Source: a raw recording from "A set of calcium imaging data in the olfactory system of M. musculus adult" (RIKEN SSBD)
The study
The authors use in vivo two-photon GCaMP imaging of the adult mouse olfactory system, from sensory neurons to mitral/tufted cells, to compare activity during nasal airflow and during odors at several dilutions.

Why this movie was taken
It is one trial of a concentration series with acetophenone, guaiacol and blanks; nobody chose it for what it shows. A tracheotomized mouse receives artificial sniffing (one cycle per 0.6 s, inferred). The odor is guaiacol 1:900 (inferred from the file label). GCaMP3 reports calcium in mitral/tufted cells, inferred to be dendrites in glomeruli. Both panels show the same 477 x 24 µm strip, 0.66 µm per displayed pixel. Top: fluorescence in gray. Bottom: dF/F against the mean of 48-53 s: black no change, red +30%, yellow +80%, white +150% or more, blue -25%, cyan -50%. The 211 frames, 0.104 s apart, each average 3 scans and cover 48.0-69.9 s of a 73 s recording. Odor times are not recorded; onset near 55 s is inferred from other trials of the series, and the offset is unknown. Motion and bleaching are uncorrected, so tissue shifts can mimic signal changes; detector offset is not subtracted.

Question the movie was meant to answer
Does calcium fluorescence in this strip change during the trial, and if so where, when and in which direction?

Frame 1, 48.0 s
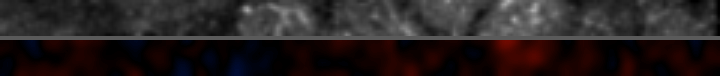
The mitral and tufted cells, the output neurons of the olfactory bulb, are near baseline here. Each typically sends a tufted primary dendrite into one glomerulus, where axons of sensory neurons sharing one odorant receptor release glutamate onto it. Depolarization and spiking admit calcium, which brightens GCaMP3, while periglomerular and other interneurons can restrain the same dendrites. The strip crosses several rounded, mottled patches roughly 50 µm wide, probably glomerular tufts cut by the narrow scan, with darker gaps that may hold interneuron somata, glia or vessels lacking indicator.

Because the trachea is opened, the pump rather than breathing draws air through the nose. Sensory neurons can respond to airflow itself as well as to odor, so guaiacol may add to, reshape or suppress activity already paced by the 0.6 s cycle. Odor is expected only near 55 s.

Most of the strip lies close to its 48–53 s mean. The brightest patch is the exception, raised by about 7% overall and up to 15% in part of its tuft. Its dendrites may be in an active phase of a sniff or firing spontaneously, but one frame cannot separate these from noise or a small tissue shift. Resting brightness also reflects indicator expression and focus, so brighter patches need not be more active.

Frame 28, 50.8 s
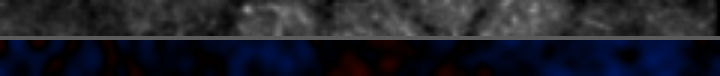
The mitral and tufted cell dendrites already follow the artificial sniff before the expected odor, rippling once per 0.6 s around baseline with no sustained rise or fall. The bright-rimmed tuft, two glomeruli away from the brightest patch, swings most: it dips about 7–12% below its mean near 48.5, 49.0, 49.7 and 50.3 s, rises to about +5% at 49.4 s and +9% at 50.5 s, and is falling again now. The far end ripples nearly as strongly, the other tufts by only a few percent.

All the tufts brighten and dim almost together, within about 0.1 s of one another. A shared airflow drive would do this: in other work airflow alone excites sensory axons in about half of glomeruli, with a strength that varies between glomeruli (PMC13116878). The same ripple appears in a blank trial of this series, so it needs no guaiacol. GCaMP3 decays over hundreds of milliseconds, which probably blunts each swing. The tissue shifts sideways by far less than a micrometer with the pump, too little to explain the larger ripples; movement in depth is harder to exclude. Because the reference averages the same period, the dips are troughs of this rhythm, not evidence of inhibition.

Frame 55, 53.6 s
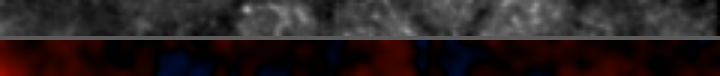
The mitral and tufted cell dendrites of the bright-rimmed tuft pass through a run of stronger sniff-paced calcium rises before the expected odor. Three successive cycles peak at about +13% at 51.8 s, +14% at 52.4 s and +17% at 53.0 s, each falling back to near the mean in between; by 53.6 s the tuft is again within a few percent of it. Airflow pacing explains the 0.6 s spacing, and spontaneous waxing of these cells' excitability could explain why three sniffs count for more, since a blank trial of this series shows a similar strong run without odor. Its outline stays put, so sideways motion is unlikely.

The other tufts ripple with the same timing but more weakly, so glomeruli probably differ in airflow drive. At 53.5–53.6 s another of these shared rises spreads over the strip, about 8% in the dim tissue at one end and least distinct from baseline in the second glomerulus along. No tuft holds a sustained change yet.

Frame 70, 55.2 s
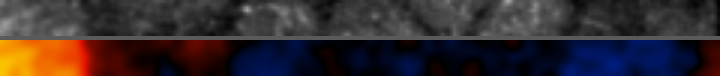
The mitral and tufted dendrites of one glomerulus at the strip's end have switched on strongly, probably as guaiacol reaches sensory neurons whose receptor binds it. Their calcium signal is near baseline at 54.9 s and about 60–75% above it by 55.2 s. This timing fits the inferred odor onset, and a rise within 0.3 s fits glutamate from the converging axons rapidly depolarizing the tuft and driving spikes. The rise stops abruptly at one side, as expected if a single glomerulus about 55 µm wide receives the input; adjacent tissue rises only weakly. Motion is an unlikely cause because the neighboring tufts keep their outlines.

The other tufts are slightly below their means, but similar strip-wide dips at 53.8 and 54.5 s suggest a recurring trough at roughly the sniff interval, from airflow or pump-linked motion, rather than odor inhibition. The dim end I described at 53.6 s now looks like a quiet glomerulus, and its weak rise then was probably part of this ripple.

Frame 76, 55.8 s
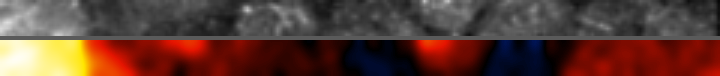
The mitral and tufted dendrites of the end glomerulus are being driven again before their calcium has cleared, so the guaiacol response builds in steps. The signal climbs to about +80% by 55.3–55.4 s, pauses with a slight dip at 55.5 s, then rises to roughly +100–150% by 55.8 s. The two rises begin about 0.6 s apart, as expected if each artificial sniff delivers a fresh volley of sensory input and slow GCaMP3 decay lets the volleys sum.

Adjacent tissue brightens in a gradient to about 30–40% beside the glomerulus, probably from out-of-focus light or neighboring processes rather than a second tuft. A separate tuft beyond the middle also rises gradually, reaching about +30% along one edge while its immediate neighbor stays slightly below its mean. That contrast suggests a weaker, glomerulus-specific response, though it needs to persist. The far end reaches about +16% at 55.8 s, three times its rise at 55.4–55.5 s and above every earlier ripple peak here. A blank trial's far end briefly reached about +20% at the same stage, however, so airflow or the odor valve could still explain it.

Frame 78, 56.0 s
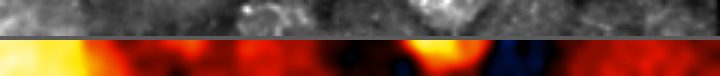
The mitral and tufted dendrites of a second glomerulus, the tuft beyond the middle, have now joined the guaiacol response. Their calcium signal climbs from about +30% along one edge at 55.8 s to roughly +80% by 55.9 s, and the elevated area broadens slightly by 56.0 s. The tuft keeps its outline and its immediate neighbor stays slightly below its mean, so glomerulus-specific input is more likely than motion. Its strong rise comes about one sniff after the end glomerulus switched on, as it also does in a guaiacol 1:300 trial of this series. Probably its receptor binds guaiacol more weakly, or the first sniff catches only the leading edge of the odor and excites just the most sensitive glomerulus.

The end glomerulus passes its peak and eases slightly while still near or above +100%, as expected if this sniff's volley is ending and GCaMP3 is only beginning to decay.

The bright-rimmed tuft rises from about +8% to +25%, and the far end reaches about +23%. Both now exceed their largest pre-odor ripples, about +17% and +9%, so they too are probably recruited by this second sniff, although one sniff alone cannot exclude stronger airflow drive.

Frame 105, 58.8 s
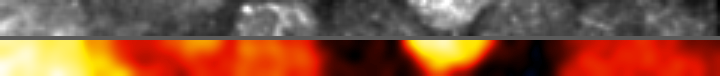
The mitral and tufted dendrites now hold the guaiacol response across many sniffs, each glomerulus rising and falling once per 0.6 s cycle on top of a sustained elevation. The end glomerulus is already at its plateau, swinging between about +95–110% and +125–135%. The second glomerulus gains over three or four sniffs, its peaks growing from about +70% to +125% with troughs near +80%, probably because weaker input sums as odor and GCaMP3 signal accumulate. The bright-rimmed tuft climbs in the same way to peaks near +55%, and the far end swings between about +15 and +33%, well above its pre-odor ripple, so both respond to odor more plausibly than to airflow alone. Tissue between the end glomerulus and the bright-rimmed tuft holds about +30%, probably diffuse neuropil.

Guaiacol also pulls the glomeruli apart in time. Before odor they rippled nearly in phase; now the second and bright-rimmed tufts peak about 0.2 s after the end glomerulus, and the far end about 0.13 s after it. Sensory input or local inhibition that differs between glomeruli would do this, whereas pump motion would move all together.

One tuft flanking the second glomerulus sits about 2–5% below its mean in the first sniffs before recovering, a hint of weak, brief suppression; the flank on the other side stays slightly raised. Neither follows the strong responses, which argues against strip-wide brightening.

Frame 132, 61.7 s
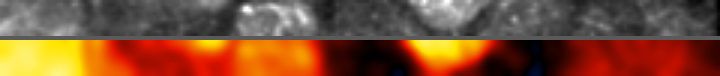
The mitral and tufted dendrites keep responding to each sniff about six seconds after guaiacol arrived, so sensory drive is continuing; GCaMP3 decay alone would have let the signal fall by now. The end glomerulus weakens slowly, its sniff peaks slipping from about +120% to +105–115% and its troughs from +95% to about +80–85%, as mild receptor adaptation or periglomerular inhibition would produce. The second glomerulus holds peaks near +130% until 60.8 s, then manages only about +108% at 61.4 s and is near +80% now, so its drive may be starting to fail.

These two glomeruli often change in opposite directions because the second peaks about 0.2 s, a third of a cycle, after the first. Different latencies from sniff to output fit this, and such diversity is known for mitral and tufted cells under artificial inhalation (PMC6597857).

The bright-rimmed tuft builds to nearly +70% at 61.4 s and then slips to about +53%. Beside it, a small patch cut by the strip's edge rises from about +50% to +74% at 60.3 s and stays near +60–70%, probably the margin of another recruited glomerulus. The far end beats with every sniff between about +15 and +39%, a weaker but clear response; in a blank trial it falls slightly below its mean at this stage. The tufts flanking the second glomerulus stay close to baseline.

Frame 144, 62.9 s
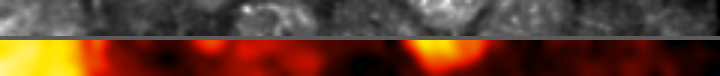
Most glomeruli now lose their guaiacol response together, while the end glomerulus keeps being re-excited. Within about a second the mitral and tufted dendrites of the bright-rimmed tuft fall from about +53% to +21%, the small patch beside it from +60% to under +30%, and the neuropil toward the end glomerulus from +26% to under +10%. The second glomerulus drops from sniff peaks of +108% to a flat +60%, its sniff rhythm almost gone. The far end still rises with each sniff, to +27% at 61.9 s and +18% at 62.5 s, then nears baseline.

Such a shared fall suggests that odor delivery has ended, since adaptation would probably differ between glomeruli. It comes about six seconds after the response began; in two acetophenone trials of this series the far end is held below baseline for almost exactly six seconds and then released, which points to a similar odor pulse. The offset itself is still inferred.

The end glomerulus dips to about +72% at 62.1 s and +64% at 62.7 s and recovers to roughly +90–95% after each dip. Its receptor is probably sensitive enough for guaiacol lingering in the nose to excite it at every sniff, while weaker binders drop out. Outlines hold, so motion is unlikely.

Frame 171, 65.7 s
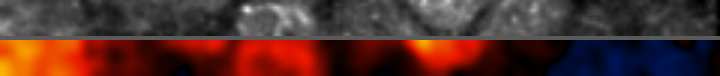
The mitral and tufted dendrites of the end glomerulus go on answering each sniff while their guaiacol response slowly declines. Sniff peaks shrink from about +90% to +75% and troughs sink from +60% to +48%, the low value at 65.7 s being one of these troughs. Guaiacol lingering in the nasal mucus and thinning with each cycle would fit, though adaptation or periglomerular inhibition could contribute. GCaMP3 alone would decay faster, and it could not produce fresh peaks, so input persists.

The second glomerulus slides from about +60% to +37%, with smaller rises to about +60% at 63.9 s and +50% at 65.2 s. These come during the end glomerulus's troughs, about 0.4 s after its peaks, so the second glomerulus now responds later in the cycle than it did at full odor. Weaker sensory drive probably delays it, or local inhibition now shapes its timing more.

The bright-rimmed tuft ripples downward from peaks near +40% to under +30%, still trailing the end glomerulus by about 0.2 s. The far end returns to its pre-odor level, beating a few percent above and below its mean; its dip to about −5% at 65.7 s is a trough of that airflow rhythm, not evidence of inhibition.

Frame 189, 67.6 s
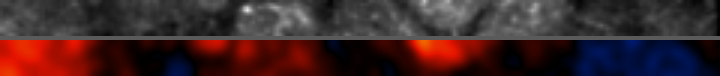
The mitral and tufted dendrites of the end glomerulus still respond to every sniff, but each volley is weaker, so guaiacol drive is probably fading. Averaged over the tuft, their calcium signal peaks near +70% at 66.0 s, +60% at 66.7 s and +55% at 67.2 s, with troughs sinking from about +50% to under +30%. Fast swings on a slow decline fit less odor per sniff, though receptor adaptation or presynaptic inhibition could contribute.

The second glomerulus runs nearly opposite, about +46% at 66.4 s against 25–30% at 66.1 and 66.8 s. Sniffs therefore seem to drive the two at different latencies. Sideways pump motion is too small to explain the swing, and the second glomerulus barely rippled before odor, which argues against a uniform brightness change or movement.

The far end alternates between roughly +5% and −8%, nearly in step with the end glomerulus and much as it did before odor, so its dips are probably airflow ripple, not sustained inhibition. The bright-rimmed tuft drifts down, its peaks falling from about +28% to under +20%.

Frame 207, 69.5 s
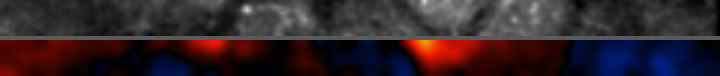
The mitral and tufted dendrites of the end glomerulus have nearly finished their guaiacol response, because each sniff now evokes less and GCaMP3 clears further in between. Peaks 0.6 s apart shrink from about +43% at 67.8 s to +34% and then +24%, while troughs sink from +20% to about +9%. Falling odor or adaptation would both fit.

The second glomerulus declines only slowly, swinging between about +20% and +34% over its tuft, and from about 68.2 s it often stands above the end glomerulus. It is not simply better driven: it lost most of its sniff-paced response near 61.5 s, when the weaker glomeruli did, and what remains is a slow tail with a small ripple. Odor lingering in the mucus, prolonged glutamate release or sustained firing of its tufted cells could maintain it. In other work some glomeruli keep receiving glutamate after odor offset (PMC8059884). A slight change of focus could also add to it.

Its ripple still peaks about 0.2 s before that of the end glomerulus, or equally 0.4 s after it. The bright-rimmed tuft is down to about +3 to +17% and still trails the end glomerulus by 0.1–0.2 s. The far end swings between about +5% and −10%, averaging a few percent below its mean, too little to establish sustained inhibition.

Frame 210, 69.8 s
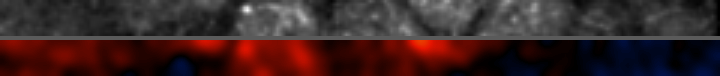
The mitral and tufted dendrites of the bright-rimmed tuft are driven once more, probably by a sniff, while the guaiacol response fades elsewhere. Their calcium signal rises from about +3% at 69.5 s to about +18% at 69.8 s, no more than their strongest pre-odor ripples, so airflow alone may now suffice. The end glomerulus rises too, from roughly +9% to +16% at 69.6–69.7 s, but is already falling while the bright-rimmed tuft still climbs, the same order as in earlier cycles.

The second glomerulus falls from about +60% to +35–40% at its core, again opposite to the others, but remains elevated: some drive outlasts the end glomerulus's response. The far end rebounds from about −7% to near its mean, then dips again. The tuft between the bright-rimmed and second glomeruli also rises weakly, to about +8%, so shared airflow or movement in depth contributes, and sustained inhibition remains unsupported.

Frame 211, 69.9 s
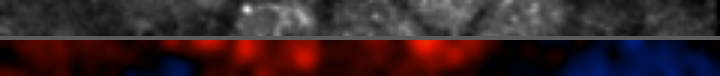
The mitral and tufted dendrites of the end glomerulus are between sniff-driven volleys again. Their calcium falls in 0.1 s from about +10% to +6%, reaching the pre-odor mean at its outer edge, so the guaiacol response there is almost over. The bright-rimmed tuft stops climbing and becomes patchier, still near +25% at two spots, which fits the end of a sniff transient, though noise could explain the patchiness.

The second glomerulus stays near +35% at its core, about +20% over the tuft, and its elevated area spreads slightly as the others fade. Its tufts are probably still receiving some input, although a slow focus change could contribute. The far end sinks to about −6%, another ripple trough like those before odor, not proof of inhibition.

Overall, the trial shows glomerulus-specific, sniff-paced rises from about 55 s. Most fell together near 61.5–62.5 s, as expected if odor ended then, while the end and second glomeruli faded over the following seconds with no clear sustained suppression. Without a recorded odor offset, clearance and adaptation cannot be fully separated.

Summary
Sensory neurons sharing one odorant receptor converge on a glomerulus, where they excite the dendrites of mitral and tufted cells; GCaMP3 reports the resulting calcium. Before odor (48.0–54.9 s), the dendrites ripple together at the 0.6 s artificial sniff, most strongly in the bright-rimmed tuft (peaks to +17% at 53.0 s) and the far end, as they also do in a blank trial; airflow is the likely drive. At 55.1–55.2 s the end glomerulus switches on, probably as guaiacol arrives, and successive sniffs raise it to about +130% by 57 s. The second glomerulus, the bright-rimmed tuft and the far end join one sniff later, reaching sniff peaks of about +130%, +70% and +30–39%, while the tufts flanking the second glomerulus stay within about 15% of baseline. Near 61.5–62.5 s most responses fall together, probably because odor ends. The end glomerulus keeps answering each sniff with shrinking peaks and is almost at baseline by 69.9 s, when the second still holds about +20%. Lingering odor probably sustains these tails; adaptation and inhibition may contribute.

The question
Yes, for this trial. Calcium fluorescence clearly changes, and the sustained direction is upward. The end glomerulus rises from 55.1 s; the second, the bright-rimmed tuft and the far end rise from 55.8–56.0 s and are still raised at 61.7 s beside near-baseline neighbors. The far end averages +25% during the response and is back at its pre-odor rhythm by about 63 s; its later dips are ripple troughs. In a blank trial the second and end glomeruli hardly change and the far end drifts slightly downward, while guaiacol 1:300 recruits the same glomeruli in the same order, so the rises are very probably odor-driven. Sideways motion is far too small to explain them. One flanking tuft dips by 2–5% in the first two seconds, in both guaiacol trials but not the blank, a possible weak, brief suppression; no sustained suppression is established. Odor times are inferred: a six-second pulse from about 55 s fits this trial and the abrupt release of the far end in acetophenone trials.

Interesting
1. Guaiacol separates glomeruli in time. Before odor they ripple within 0.1 s of one another; during odor the second and bright-rimmed tufts peak 0.2 s after the end glomerulus, and after about 63 s the second lags by 0.4 s. Different sensory latencies or local inhibition could cause this; onset times of glutamate input differ by up to about 0.1 s between glomeruli in other work (PMC8059884). I am confident of the lags, unsure of the cause. Record pump phase and image sensory axon terminals beside the dendrites.

2. After the likely offset the end glomerulus follows every sniff for some eight seconds, whereas the weaker responses collapse in one or two. A sensitive receptor detecting guaiacol left in the mucus would explain this, and at guaiacol 1:300 its response at 66–69.5 s is larger still. The second glomerulus behaves differently, losing most of its sniff-paced response at offset but keeping a slow tail. Confidence is moderate. Monitor odor at the nose and flush it with clean air at different delays.

3. Lateral suppression is slight here: the flanking tufts stay near baseline while the second glomerulus exceeds +100%. GCaMP3 can report suppression in this strip, because acetophenone silences the far end's airflow rhythm and holds it about 10% below its mean. Guaiacol at this dilution may therefore recruit little inhibition, but quiet tufts would hide it. Record voltage, or block GABA receptors during airflow-evoked activity.

